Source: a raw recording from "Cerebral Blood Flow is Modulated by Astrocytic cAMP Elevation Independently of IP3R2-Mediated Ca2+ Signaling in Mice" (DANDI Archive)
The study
The authors ask whether a rise in cAMP in astrocytes, the cells that wrap brain blood vessels, changes vessel diameter, and whether this needs calcium release through IP3 receptor type 2. In test mice, astrocytes carry bPAC, an enzyme that makes cAMP under blue light.

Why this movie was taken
It is one of many recordings, not chosen for what it shows. This is a control for the bPAC mice: a male C57BL/6J mouse, about 10 weeks old, under ketamine-xylazine anaesthesia. A one-photon macroscope views somatosensory cortex from above. A red astrocyte calcium indicator brightens as calcium rises; vessels are dark and single cells are not resolved. Left: fluorescence at fixed contrast. Right: smoothed change from the first 14 s (mid-grey none, white brighter, black dimmer; -20% to +20%). Blue light is on from 14.2 to 15.2 s; an even flash then is light leaking into the camera. The 150 frames are 0.6 s apart (0 to 89.4 s), each averaging three raw frames, and are an excerpt of a longer recording. Blood volume, movement and bleaching also alter brightness; motion and bleaching are uncorrected. Scale is not recorded, and the picture may be rotated or mirrored.

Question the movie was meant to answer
Without bPAC, does a 1 s blue-light pulse alter the astrocyte calcium signal or the vessels, and if so when and where?

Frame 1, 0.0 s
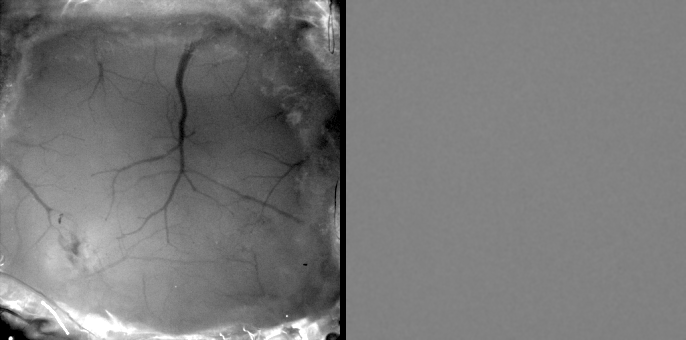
Astrocytes fill this somatosensory cortex and wrap its vessels with endfeet, so they can sense synaptic activity and neuromodulators and signal to the smooth muscle that sets vessel diameter. In astrocytes generally, noradrenaline and other Gq-coupled signals open IP3R2 on the endoplasmic reticulum and raise cytosolic calcium, while cAMP is a separate pathway whose effect on calcium and vessels the study is testing. These astrocytes carry the calcium indicator but no bPAC, so blue light should not generate cAMP through that enzyme. Any response must come from light itself, for example heating, direct relaxation of vascular muscle or photoswitching of the indicator, or from spontaneous activity.

The cortex is at rest, before the pulse. The astrocytes give a diffuse glow pooled from many cells and depths, and the change map is almost uniform at zero, so no region departs from its baseline calcium signal. Blood shows as dark, since haemoglobin absorbs light and vessels hold no indicator; a thick surface trunk divides into fine branches with sharp edges. Its shape alone does not tell artery from vein. Anaesthesia probably keeps the astrocytes quiet, because xylazine suppresses noradrenaline release. An uneven bright patch with dark spots beside one lateral vessel may be an injection site or local damage.

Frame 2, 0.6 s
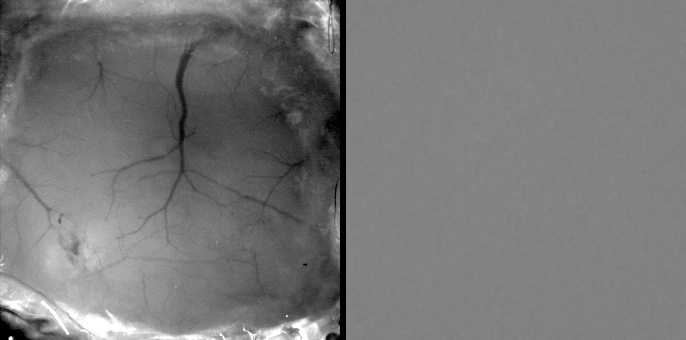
The cortex stays at rest over this 0.6 s: the astrocytes' pooled calcium signal remains at baseline across the whole window, with the change map still uniformly near zero, and the surface trunk and its branches keep the same course and apparent width. The faint mottling is no larger than frame-to-frame noise, so it does not count as calcium activity.

This steadiness is limited evidence. Astrocyte calcium transients in other preparations usually take seconds to rise and fall, and slow vasomotion of arterioles cycles over roughly ten seconds, so 0.6 s is too short to exclude either. Brief events confined to single cells or endfeet would also be averaged away here. What the interval does show is that no synchronous, cortex-wide calcium rise or abrupt blood-volume shift is under way before the blue light.

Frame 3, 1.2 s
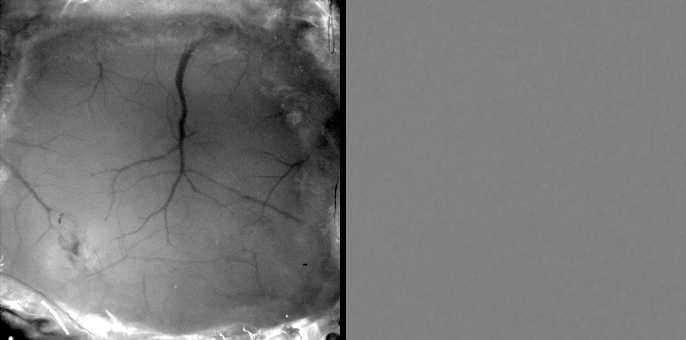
The cortex did not visibly change between 0.6 and 1.2 s. The astrocytes' pooled calcium signal slips by only about 0.3%, evenly and within about twice the usual frame-to-frame flicker, and the map shows only fine mottling that reshuffles from frame to frame without growing or spreading. The vessels keep their course and apparent width.

Vessel outlines are also absent from the change map. A shift of the brain, or a clear change in vessel width, would probably leave paired bright and dark edges along the trunk, so the tissue is holding still and vascular tone appears steady at this resolution. Because the surface vessels are large, small diameter changes in penetrating arterioles or capillaries could still go unseen. The baseline now covers just over a second, still too short to rule out slow vasomotion or gradual bleaching before the pulse.

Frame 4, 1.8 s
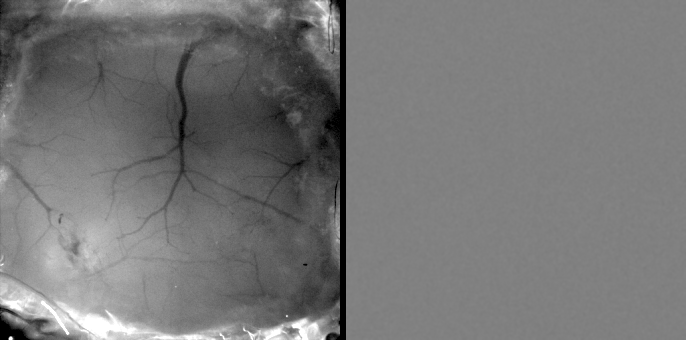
The cortex stays at rest from 1.2 to 1.8 s, with the astrocytes' pooled calcium signal still at baseline and the trunk and its branches unchanged in course and apparent width. The faint mottling again rearranges without building up anywhere.

The uneven bright patch beside the lateral vessel is quiet too. Injured tissue can host astrocytes with abnormal calcium transients or launch a spreading depolarization, which in other cortical preparations produces a large calcium wave creeping outward at millimetres per minute. Neither a local rise nor an advancing front appears here, so the patch's brightness is a steady feature over this interval, perhaps from denser indicator expression or scar autofluorescence, rather than ongoing calcium release. Resting calcium that is steadily high would not show, because the map reports only change from baseline.

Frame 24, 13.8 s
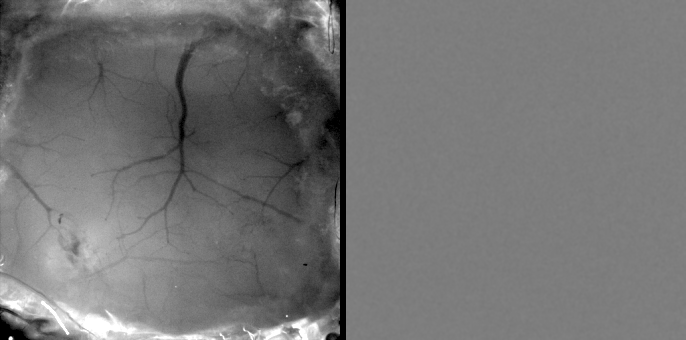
The cortex reaches the last moment before the blue pulse essentially unchanged, so any later response starts from a quiet state. The astrocytes' pooled calcium signal shows no transient in any frame from 1.8 to 13.8 s, either across the cortex or in a local spot, and the trunk, its branches and the patch beside the lateral vessel look the same throughout.

The whole cortex has dimmed by about half a percent since 1.8 s, gradually and almost equally in every region. Such an even, slow loss is probably indicator bleaching, although a small global fall in resting calcium or rise in blood volume could look similar. It matters because continued drift would produce gradual dimming after the pulse without any light response.

The brain does not shift detectably, no vessel edges stand out in the map and the trunk's width holds to within about 1%, which argues against dilation or constriction before the light. A sizeable vasomotion cycle in the large surface vessels would have shown over these 12 s; small cycles in deep arterioles would not.

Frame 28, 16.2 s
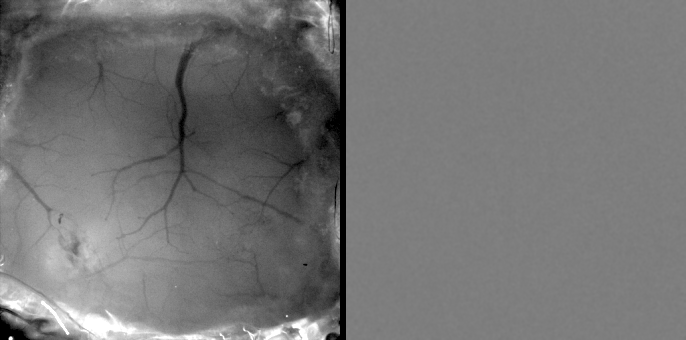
The astrocytes show no calcium response that outlasts the blue pulse by more than a fraction of a second. The whole field brightens together while the light is on, by about 15% at 14.4 s and 11% at 15.0 s, mostly as leaked light or light-excited fluorescence. Vessels brighten slightly less than tissue, probably because haemoglobin absorbs blue light, and scattered spots near the window margin brighten more, probably by reflection or autofluorescence.

A faint remainder of about 0.8% is left at 15.6 s and is gone, to within about 0.1%, by 16.2 s. It lies over the exposed cortex and fades toward the window margin, unlike the leak, so it probably comes from the tissue itself. Brief photoactivation of the indicator is the likeliest cause: one red indicator, R-GECO1, is photoactivated by blue light and relaxes with a half-life of 0.6 to 0.9 s (PMC3586699). This movie does not say which indicator is used. A small, very brief calcium rise cannot be excluded, though IP3R2 transients in astrocytes typically take seconds to rise and decay.

The trunk and branches keep their width, and no edges remain in the map, so there is no detectable immediate vascular response. One second after the pulse is too early to exclude slower calcium release or dilation.

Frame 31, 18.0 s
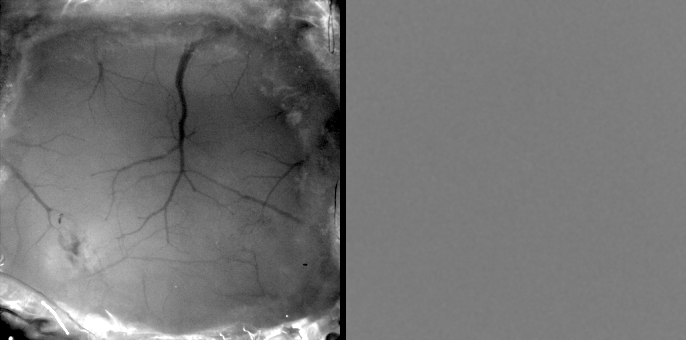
The astrocytes still mount no calcium rise by 18.0 s, nearly 3 s after the light went off, and the trunk, its branches and the patch beside the lateral vessel keep their appearance. This interval is informative because astrocyte calcium release driven by Gq signals in other preparations would often be under way within a few seconds, although slower responses remain possible.

The tissue is about 0.3% dimmer at 18.0 s than at 16.2 to 17.4 s, evenly and without a centre. That is too close to the frame-to-frame flicker to call a response. If it persists, continued bleaching or a slight rise in blood volume would explain it as well as a fall in calcium. In other work, blue light alone dilated arterioles by about a quarter in naive mice under ketamine-xylazine, without raising astrocyte calcium (PMC5290324). Such dilation should darken the map preferentially along arterioles, and no convincing vessel pattern appears here, though small or deep changes would be missed.

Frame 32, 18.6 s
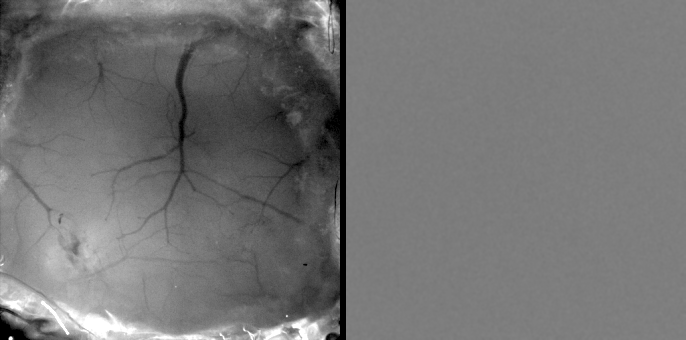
The cortex did not visibly change between 18.0 and 18.6 s. The astrocytes' pooled calcium signal stays near its pre-pulse level about 3.4 s after the light went off, and the change map shows only fine mottling, with no local rise or spreading front. The possible slight, even dimming noted at 18.0 s does not clearly deepen, so it still cannot be told from flicker or slow bleaching.

The trunk and its branches keep their apparent width, and no convincing vessel pattern emerges in the map. If the blue light had relaxed arteriolar muscle strongly, the widening column of blood would probably be starting to darken the tissue along those vessels by now. A weak or slower dilation remains possible, because light-evoked flow changes in other work develop over several seconds, and calcium events confined to a few endfeet would be averaged away.

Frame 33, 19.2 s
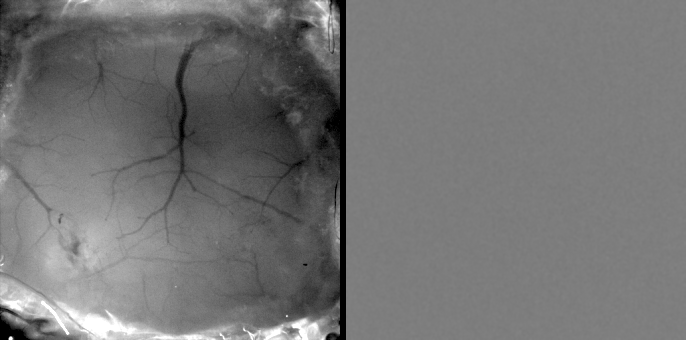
The cortex did not visibly change between 18.6 and 19.2 s, so about 4 s after the blue light went off the astrocytes still show no pooled calcium rise, and the trunk and its branches keep their course and apparent width. The tissue's brightness is the same at both moments to within about 0.1%.

A flat map could in principle hide two opposing effects, because a calcium rise brightens the indicator while extra blood absorbs its light. That is unlikely here: dilation would probably be concentrated along arterioles and a calcium rise spread through the tissue between them, so the two would have to match closely everywhere to leave no vessel pattern. The simpler reading is that neither has changed detectably so far, though slower or very local responses remain possible.

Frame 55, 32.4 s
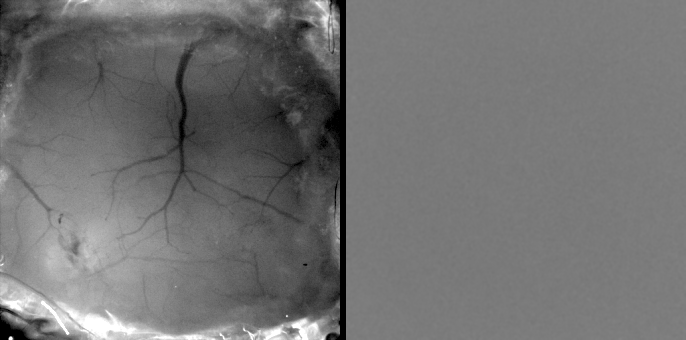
The astrocytes still show no pooled calcium rise about 17 s after the blue light went off, and none of the frames between 19.2 and 32.4 s contains a transient, cortex-wide or local. The tissue has instead dimmed slightly, by roughly 0.4% since 19.2 s, mostly by about 22 s. The loss holds across successive frames, so it is more convincing than the earlier flicker. It is widespread and does not follow the vessels; the brightest cortex, around the patch beside the lateral vessel, loses slightly more than the rest.

Slow bleaching of the indicator is the likeliest cause, since a similar faint drift was already present before the pulse and bleaching should weigh most where indicator contributes most of the light. A small, cortex-wide fall in resting calcium or rise in capillary blood volume could look the same.

The trunk's width stays within about 2% of its baseline and the thinner branches within about 3%, and they leave no clear outlines in the map, so no sizeable dilation, constriction or brain shift occurs in the surface vessels.

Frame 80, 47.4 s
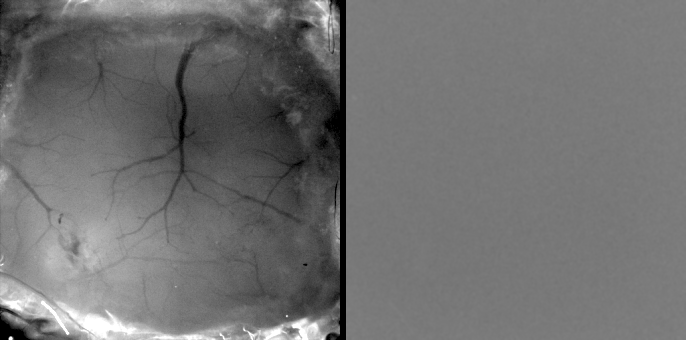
The astrocytes still show no pooled calcium rise about 32 s after the blue light went off, and every frame from 32.4 to 47.4 s is free of a cortex-wide or local transient. Their signal has dimmed by only about another 0.3% since 32.4 s. The loss is widespread, without a moving front or a vessel pattern, but it is slightly larger in the brightest cortex around the lateral patch than toward the window margin.

The slow continuation without recovery favours indicator bleaching over a light-evoked fall in calcium or rise in blood volume, either of which would probably have begun to reverse this long after a 1 s pulse. The gradient fits too, because brighter cortex probably has more indicator or stronger illumination. A lasting, cortex-wide shift in calcium or blood volume is not excluded.

The trunk and branches keep their width and leave no edges in the map, so vascular tone shows no sustained change. This also weighs against a delayed response in the surface vessels or in pooled astrocyte calcium during this period.

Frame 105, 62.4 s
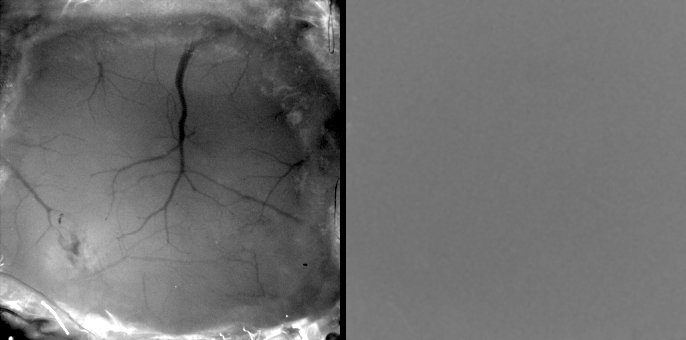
The astrocytes still show no pooled calcium rise about 47 s after the blue light went off, and no frame from 47.4 to 62.4 s holds a cortex-wide or local transient. Their signal has dimmed by roughly another 0.4% since 47.4 s, spread over the tissue with no front or clear vessel pattern. Nearly all of that loss comes after about 56 s; before then the signal is flat.

This pause and resumption is shared by the margin around the window, so it probably reflects small changes in illumination or detection rather than calcium. Underneath it, slow indicator bleaching under continuous excitation remains the best explanation of the long decline. A gradual, cortex-wide decline in resting calcium or a rise in capillary blood volume remains possible, and this control alone cannot separate them.

The trunk and branches keep their width, so no sustained dilation or constriction is detectable. The absence of a cortex-wide calcium rise also gives no sign of arousal, which in other work drives astrocyte calcium through noradrenaline, and fits continued anaesthesia. Events in single cells would still be averaged away.

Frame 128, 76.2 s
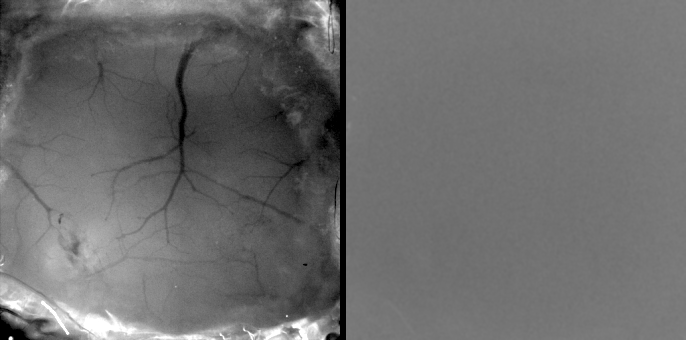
The astrocytes still show no pooled calcium rise about 61 s after the blue light went off, and the trunk and its branches keep their course and width. No frame from 62.4 to 76.2 s shows a cortex-wide or local transient. The tissue dims by about another 0.4%, a gradual loss without a front, strongest in the bright cortex around the lateral patch and weakest at the window margin.

The dimming continues rather than reversing, which still fits bleaching best, although a slow fall in resting calcium or rise in capillary blood volume is not excluded. A faint outline in the map follows the window rim. The brain and rim hold their position, so the outline probably marks a structure that bleaches less than the tissue beside it, not movement or a change in vascular tone.

A minute after the pulse, the cortex thus shows no lasting effect of light without bPAC. Changes in single endfeet and deep arterioles could still be missed.

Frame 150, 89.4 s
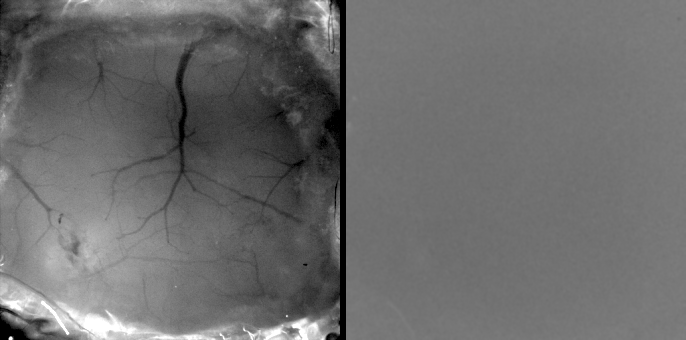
The astrocytes end the excerpt as quiet as they began: about 74 s after the blue light went off there is still no pooled calcium rise, and the trunk and its branches keep their course and width. The tissue dips to about 2.5% below baseline between 78 and 86 s, then recovers by about 0.3% to end near 2.2%. The margin around the window makes the same small dip and recovery, so this is probably a change in illumination or detection, not in calcium.

The overall loss is largest in the brightest cortex, nearly 3% around the lateral patch, and only about 1.3% at the window margin. Vessels dim slightly less than the tissue beside them, by about 0.3%. Both patterns fit bleaching of an indicator that sits in the tissue and not in blood, but a small lasting fall in calcium or rise in capillary blood volume cannot be fully separated from it.

A 1 s pulse without bPAC thus causes only the flash and its brief aftermath, with no detectable later calcium or vascular response. A clear, sustained response in bPAC mice would therefore be hard to blame on light alone. Changes in single endfeet and deep arterioles remain untested.

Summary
Astrocytes fill the cortex and wrap its vessels. In other work, Gq-coupled signals such as noradrenaline release calcium through IP3R2, and cAMP is the separate pathway this study drives with bPAC. Without bPAC, blue light should not make cAMP through that enzyme. From 0 to 13.8 s the astrocytes' pooled calcium showed no transient, only an even dimming of a little under 1%, and the surface trunk and branches held their width. During the pulse the whole field brightened together by up to 15%, mostly as leaked light. A remainder of about 0.8%, confined to the exposed cortex, was left at 15.6 s and gone by 16.2 s. Neither a calcium rise nor a vessel pattern followed. The tissue dimmed slowly to about 2.2% below baseline by 89.4 s. This drift began before the pulse and was fastest in the first 20 s or so, with small later pauses and a slight recovery at the end that the window margin shared. Bleaching probably explains the drift, though falling calcium or rising blood volume could contribute. Anaesthesia probably helped keep the astrocytes quiet.

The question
Without bPAC, I see no lasting calcium or vessel response to the 1 s pulse. The flash fills two frames (14.4 and 15.0 s), and its faint remainder is gone by 16.2 s. No later frame contains a cortex-wide or local rise; a small spot brightening by 1% for a few seconds would have stood out. Averaged over several seconds, the trunk's width stays within about 2% of baseline and the thinner branches within about 3%. In other work, light alone dilated arterioles by about a quarter under the same anaesthetic (PMC5290324), so a surface response of that size is excluded where arterioles are among the vessels seen. For comparison, one bPAC mouse from the same dataset brightens by about a third, peaking about 1 s after the same pulse. The movie answers clearly for large responses, but calcium events in single endfeet, deep arterioles, and anything during the flash are untested. This is one recording from one anaesthetised mouse.

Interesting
First, the cortex itself stays faintly brighter for about half a second after the light. A 3 s pulse in the same mouse left a larger remainder, over 1%, lasting slightly longer. Brief photoactivation of the indicator probably explains it, as described for R-GECO1 (PMC3586699), but a very brief calcium rise is not excluded. I am sure of the remainder, less of its cause. Repeating the pulse with a calcium-insensitive version of the indicator would tell.

Second, dimming is greatest where the cortex is brightest and about half as large at the window margin. Bleaching should look like this, and two control recordings with brighter signals lost more, about 5% and 8%. I am sure of the pattern and fairly sure of bleaching. Recording without blue light, at several excitation powers, would test it. Slow fluctuations are under 0.2% and shared with the margin, so I see no vasomotion or spontaneous cortex-wide calcium events at this scale; ketamine-xylazine may suppress them, or averaging may hide them.

Third, the bright, dark-spotted patch beside a lateral vessel persists without launching a calcium wave. The cortex around it dims most, while its spotted core dims slightly less, as if the core holds less indicator or more autofluorescence. It may be an injection site or scar. I am sure it persists, unsure what it is. GFAP staining and indicator histology would tell.

